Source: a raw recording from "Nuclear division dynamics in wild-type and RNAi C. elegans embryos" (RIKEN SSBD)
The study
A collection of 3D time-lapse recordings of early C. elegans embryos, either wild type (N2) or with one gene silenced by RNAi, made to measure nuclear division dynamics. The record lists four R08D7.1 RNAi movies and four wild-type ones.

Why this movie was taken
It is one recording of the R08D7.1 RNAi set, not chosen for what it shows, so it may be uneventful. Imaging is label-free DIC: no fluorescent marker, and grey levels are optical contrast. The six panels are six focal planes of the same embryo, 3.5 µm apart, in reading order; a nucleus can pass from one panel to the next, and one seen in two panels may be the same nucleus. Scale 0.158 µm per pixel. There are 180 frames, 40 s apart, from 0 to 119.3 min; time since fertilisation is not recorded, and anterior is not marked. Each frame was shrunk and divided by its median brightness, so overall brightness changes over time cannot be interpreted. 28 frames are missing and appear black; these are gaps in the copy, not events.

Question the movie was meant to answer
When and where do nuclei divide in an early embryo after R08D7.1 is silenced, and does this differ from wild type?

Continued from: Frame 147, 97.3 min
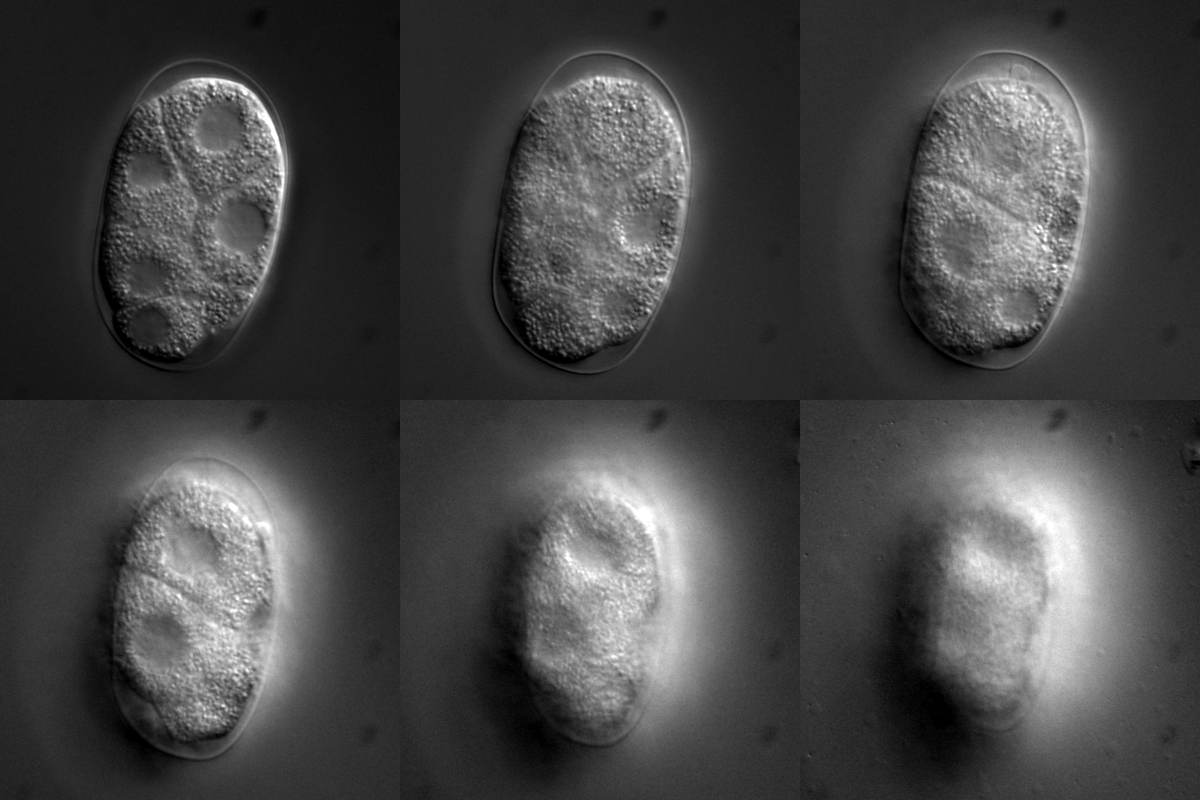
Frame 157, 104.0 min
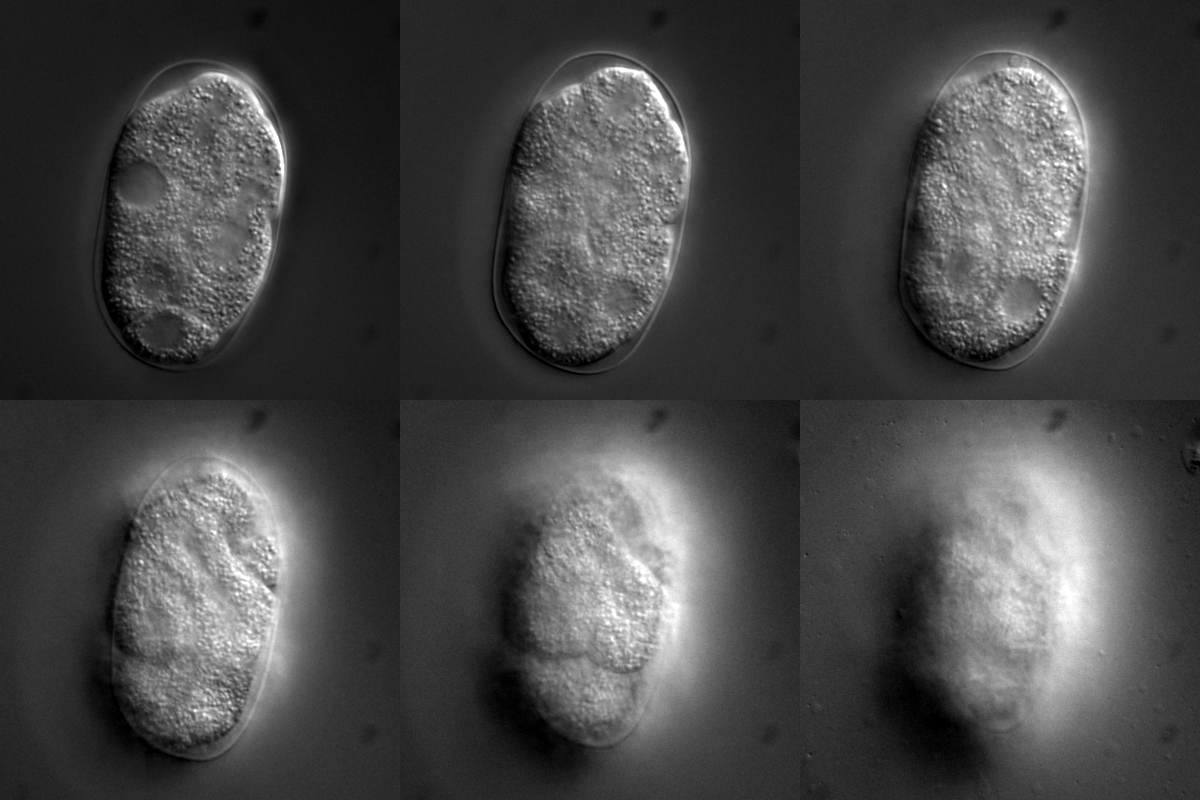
The four AB granddaughters have entered the next mitosis together, while MS, E, C and P3 remain in interphase. The AB-derived nuclei are still discrete at 98.6 min and soften by 100.6 min. Both in the first plane are gone by 102.6 min, when the deeper ABp-derived nucleus is fading, and none remains at 104.0 min. Irregular yolk-free areas replace them, as expected after envelope breakdown and spindle assembly.

Their cells reshape fastest after 102.6 min: notches appear at the anterior and dorsal surfaces, and deeper down a lobe bulges on the dorsal flank and another overlaps a posterior boundary. Anaphase elongation and early cytokinesis probably drive this, but some clefts may be older boundaries between rounded cells.

The MS nucleus keeps enlarging and crisp P3 and C nuclei persist, preserving the lineage order. Successive AB-lineage breakdowns are again about 25 min apart, as in the previous round, against 14–16 min in two wild-type embryos of this study. A stage about 5 °C cooler could explain that (Q10 near 2.8 at 20 °C; PMC12394406), though no temperature is recorded. Three other R08D7.1 embryos cycle nearer the wild-type pace, so the delay cannot be credited to the RNAi alone.

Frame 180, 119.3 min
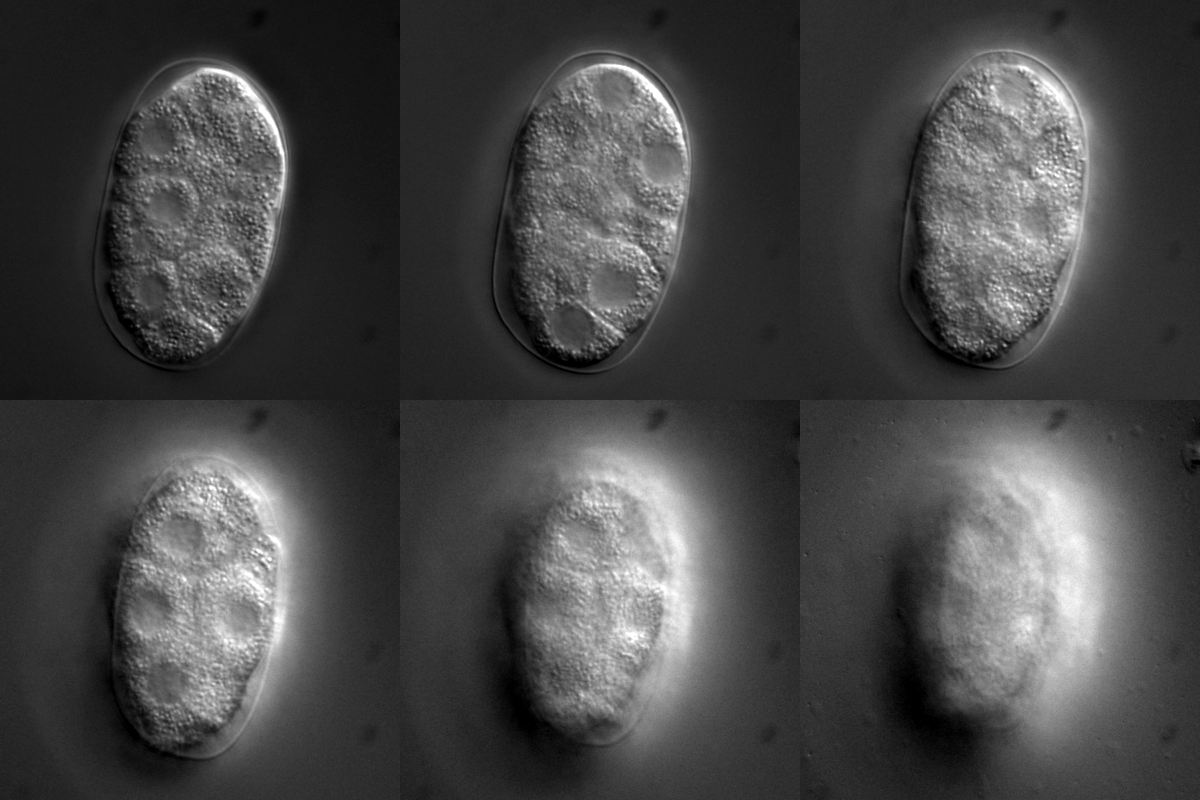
The AB granddaughters have finished dividing, and their daughters are back in interphase. The anterior notch and deeper bulges flatten between 106.6 and 109.3 min, while yolk-free patches become round nuclei, distinct by about 106–107 min in the first plane and 109 min deeper. Eight can be counted by 108.6 min: four form a diamond in the fourth plane, three lie in the first and one sits at the anterior tip.

MS and E divide next. The MS nucleus is round at 109.3 min, softens at 112.0–112.6 min and by 114.0 min is an elongated band along the embryo's long axis, as expected of a spindle. E loses its outline at about 114.6–115.3 min. Notches then cut the ventral flank, at MS from 115.3 min and at E by 117.3 min, when a boundary rings one MS daughter. The three distinct nuclei lining the ventral side at 119.3 min are therefore probably both MS daughters and the posterior E daughter; the other E nucleus is only a small clearing.

C and P3 keep crisp nuclei, fitting the slower posterior and germline cycles; P3's has moved deeper. The movie ends with normal division order and arrangement, on a timetable that has stayed slow throughout.

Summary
The one-cell embryo uses cortical actomyosin and microtubule forces to set up an axis, then divides into cells that differ in size and cycle timing. Its cortex ruffles from about 4 min and forms a pseudocleavage furrow that peaks near 18 min and relaxes. The oocyte pronucleus migrates to the posterior sperm pronucleus and meets it at 22.7 min. The pair rotates, but its envelopes break down from about 28 min while it is still posterior; the spindle reaches mid-cell only afterwards. Cytokinesis at 34.7–36.0 min gives a larger AB and a smaller P1.

AB enters mitosis first (between 49.3 and 52.0 min) and skews inside the shell as it divides by 56.7 min. P1 follows, dividing by 60.0 min into EMS and P2. ABa and ABp enter mitosis at 75–77 min; EMS furrows near 86 min and P2 near 88 min, making eight cells. The four AB granddaughters enter mitosis at 100.6–104 min and re-form eight nuclei by about 109 min. MS and E divide at about 115–117 min, while C and P3 stay in interphase.

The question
This movie answers well when and where nuclei divide up to eight cells, and fairly well to the last MS and E divisions, although chromosomes are unresolved and missing frames blur some times. The pattern looks normal: unequal P0 and P1 divisions, AB before P1, a skewed AB, then AB daughters, EMS, P2, the AB granddaughters, MS and E. The timing does differ from wild type: AB-lineage cycles last about 25 min, against 14–16 min in two wild-type embryos of the same study. But three other R08D7.1 embryos cycle at roughly 15–17 min, so the slowness belongs to this embryo or its conditions rather than to the RNAi set. Depletion was not verified and temperature is not recorded.

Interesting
1. AB-lineage envelope breakdowns are about 25 min apart (near 51, 76 and 102 min), roughly 1.7 times the wild-type interval, although division order is kept. With a Q10 near 2.8 (PMC12394406), a stage about 5 °C cooler would be enough; uneven RNAi or an unhealthy embryo are alternatives. I am sure of the interval, not the cause. Logging stage temperature while filming depleted and control embryos side by side would test it.

2. The pronuclei lose their outlines at about 75–80% of the cell's length, whereas in two wild-type and three other R08D7.1 embryos the pair sits at about 45–55% just before breakdown. Meeting to breakdown still takes about 6 min, close to the centring interval reported for controls (PMC5552355), so centring was weak or late rather than short of a normal interval. Cooling could slow it; reduced dynein pulling is another possibility. My confidence in the offset is high, in the cause low. Tracking tagged tubulin and histone in more embryos would show whether it repeats.

3. At 119.3 min the nucleus identified as C is about 6.2 µm across and that of P3 about 5.6 µm in the same plane. Nuclear size may follow cell size after the unequal P2 division, or C may be further through interphase. My confidence is moderate, since a focal plane can miss a nucleus's widest section. Nuclear and cell volumes from labelled 3D stacks, with a replication marker, would separate these.

